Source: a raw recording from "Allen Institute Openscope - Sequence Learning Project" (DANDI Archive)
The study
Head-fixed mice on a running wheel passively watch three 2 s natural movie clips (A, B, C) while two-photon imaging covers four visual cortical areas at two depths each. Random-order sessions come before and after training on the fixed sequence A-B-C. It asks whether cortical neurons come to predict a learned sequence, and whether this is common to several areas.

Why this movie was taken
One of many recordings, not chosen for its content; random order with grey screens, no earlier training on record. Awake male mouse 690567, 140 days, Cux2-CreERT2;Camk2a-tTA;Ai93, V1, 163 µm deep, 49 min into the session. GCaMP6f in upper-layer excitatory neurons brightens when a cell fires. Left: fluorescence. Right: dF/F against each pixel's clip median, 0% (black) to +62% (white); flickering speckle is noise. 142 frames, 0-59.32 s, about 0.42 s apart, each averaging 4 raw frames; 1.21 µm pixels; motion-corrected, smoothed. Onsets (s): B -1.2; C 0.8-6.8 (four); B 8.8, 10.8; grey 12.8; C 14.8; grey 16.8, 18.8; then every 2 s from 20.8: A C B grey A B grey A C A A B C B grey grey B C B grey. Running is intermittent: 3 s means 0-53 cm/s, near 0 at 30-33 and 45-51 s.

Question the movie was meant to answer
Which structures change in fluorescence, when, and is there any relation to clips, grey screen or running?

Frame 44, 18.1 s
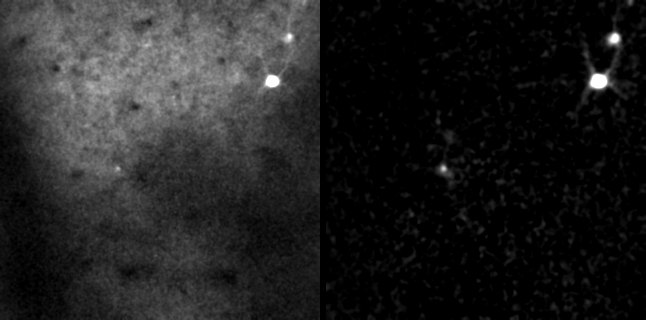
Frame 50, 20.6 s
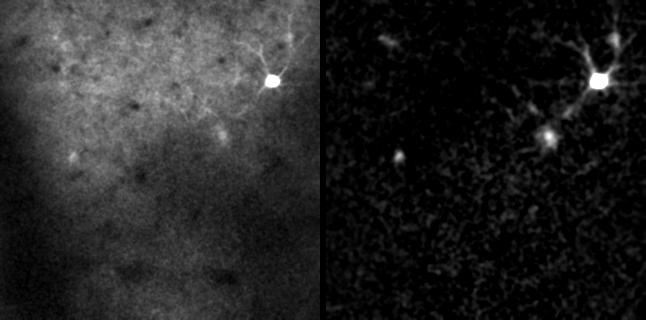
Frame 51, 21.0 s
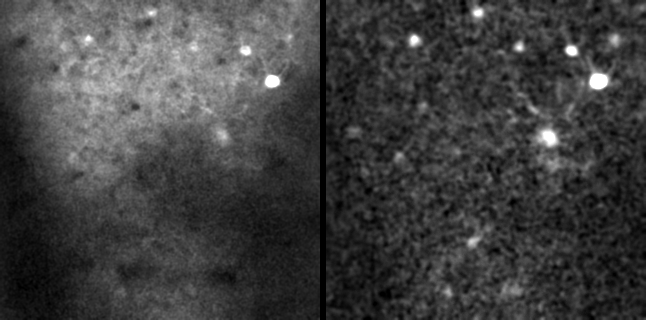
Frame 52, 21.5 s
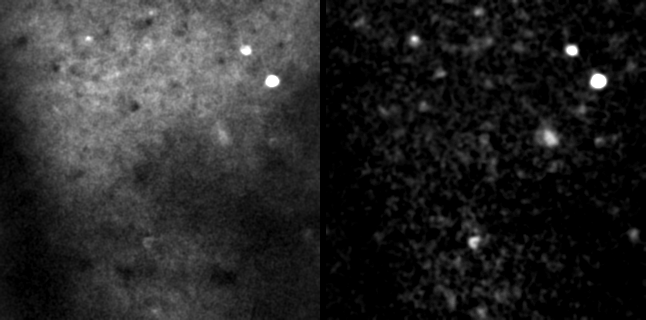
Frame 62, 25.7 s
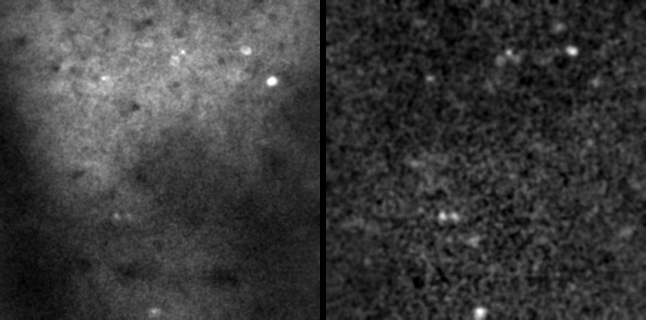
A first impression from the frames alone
Delayed, strong grey bursts filling the dendrites. Seen: bursts start 0.9-1.3 s after four of five clip-to-grey switches followed long enough, and again at 19.8 s, with dendrites glowing. The 50.1 s burst occurs with the mouse nearly still. Established: V1 OFF or luminance responses usually begin within a few hundred milliseconds, so a delay near 1 s is unusual for a simple offset response. Inference: slow release from suppression, sustained-luminance drive, or an internal state.

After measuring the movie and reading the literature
A neuron fires about 1 s into grey
One very bright neuron in a mouse's visual cortex started all five of its bursts while the screen was grey, usually about one second in, and what appears to be the same cell did so once more the next day; cells that prefer grey screens are already known, so only the long delay is unusual, and its cause is untested.

What speaks against the claim first: of nine usable grey screens over two days, three gave no burst; one onset begins only 0.45 s into grey; all-session alignment, longer grey and pupil data could not be tested.

A single conspicuously bright neuron at the right of this V1 field fires large bursts that fill its dendrites. Because its soma is clipped even at rest, I followed it by the spread of saturated pixels and by rings. In one minute 5 of 5 burst onsets lie in grey and none in clips, by a single detector with two readouts. The first clearly bright frame comes 0.87-1.28 s after grey begins, though earliest rises span 0.45-1.26 s and only three of five start from a quiet baseline. Permutation gives p=0.0003, circular shift 0.03, and 0.001 after allowing for the choice of cell among 66 ROI event sets. Clustering of delays is weaker: p=0.003, 0.03 or 0.09 according to onset definition.

The first reader did not have the next day's recording. There the matched cell makes one clear burst, about 1 s into the second of two greys, with dendrites alight. A flash at the first grey is a neighbour. This is one event, chance 0.065 by itself.

Motion is at most 0.25 pixel, no frames repeat, and the surround barely changes. Averaging four raw frames blurs onset by up to 0.42 s but cannot create a burst; smoothing is spatial. The 60 s excerpt may overstate selectivity. Timing is not off by a second: an LM cell in another mouse rises 0.21-0.24 s after 3 of 3 clip-to-grey switches. The field as a whole is less active in grey. Two nearby cells join some bursts and three bright AM cells in this mouse often rise in grey, so shared drive or over-filled cells remain possible.

I conclude that this one cell prefers grey (90%) and usually starts more than 0.6 s into it (75%). Release from suppression, slow build-up, rebound or internal state: all untested.

The dataset record does not mention this and I found no paper of the project. The nearest known work, PMC10849505, reports about 10% grey-selective cells in mouse layer 2/3 V1, some active 300 ms into grey and others ramping to its end at 800 ms. Late V1 firing at 0.4-2 s follows brief flashes, with no evident late LFP beyond 200 ms flashes (PMC4537103); visual areas ramp after image offset (PMC12094227). What is left as new is one cell's later bursts, seen again once: a modest new case.

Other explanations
1. Bursts in grey by chance: for, only five events, and the next-day hit alone is p=0.065; against, family-wise p=0.001. 5%.
2. Ordinary fast OFF or luminance response with variable threshold crossing: for, one onset at +0.45 s (+0.55 for another in one detector setting), coarse sampling; against, the three quiet-baseline onsets here and the next-day one show little or nothing before about +0.6 s. 15%.
3. Flash-type late rebound (0.4-2 s): for, matching latency and layer; against, PMC4537103 saw no evident late LFP after flashes longer than 200 ms, and clips last 2 s. 15%.
4. Internal state, pupil or eye movement following grey: untestable (no pupil; running as 3 s means). Two other cells join some bursts (n2 at 17-18 and 34 s, n4 at 20 and 34 s), which fits shared drive. 20%.
5. Unhealthy or over-filled cell: for, high baseline, and three bright AM cells of the same mouse often rise in grey (5, 4 and 3-4 of 11 greys; one of them also rises in clips); against, quiet between bursts, normal decay. 15% as a contributor.
6. Motion, focus, splicing, neuropil, or the projection/averaging/excerpt as the source of the bursts: checks argue against; <2%. The 60 s excerpt could still make the cell look more selective than it is over the session: not testable.

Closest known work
PMC10849505 (opened): nearest. Mouse L2/3 V1 two-photon; 9.4% (day 0) and 10.3% (day 5) of cells classed grey-selective; in 800 ms grey gaps a subpopulation is active about 300 ms after grey onset and another ramps to the end of grey, present before training. Same: grey-preferring V1 L2/3 cells with delayed or ramping activity. Differs: grey only 0.8 s, gratings, trial-averaged, cells not followed across days. Left as new: single-cell bursts mostly 0.9-1.3 s into a 2 s grey after natural clips, seen once more the next day.
PMC4537103 (opened): late spiking and depolarisation 0.4-2 s after a 17-50 ms grating flash in awake V1 L2/3. Same layer and latency; differs in stimulus, and no evident late LFP response after flashes >200 ms.
PMC12094227 (opened): visual-area firing ramps from image offset through omissions. Same slow growth in grey; differs in task.
PMC7237886, PMC12893793 (opened): passages seen do not report this.
PMC7043888, PMC11787536, PMC7092962: titles/openings only, not opened.

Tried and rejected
Field-wide grey rebound: rejected. With this cell and its neighbour's arbor masked, grey events are rarer than clip events (0.84 vs 2.35 per s), without a clear late peak.
Dependence on preceding clip, simple running trigger: not supported.
An automatic detector flagged this cell at the first grey (22.8 s) of rec_16015458; rejected: it is a neighbour at x=256, y=72, and the far side of the target soma stays at baseline.
The phase test of a check (p=0.002) used mixed onset definitions; withdrawn for a check.
'Grey-selective' ROIs around the cell in checks are its own skirt or dendrites; not counted.
Bright-equals-grey across the dataset: not supported; the brightest ROIs in rec_16015604, rec_16015012 and rec_16015066 show no significant grey preference.
The 2 of 122 ROIs at p<0.02 in rec_16015604 are no more than chance; I use one of them only as an example of timing.

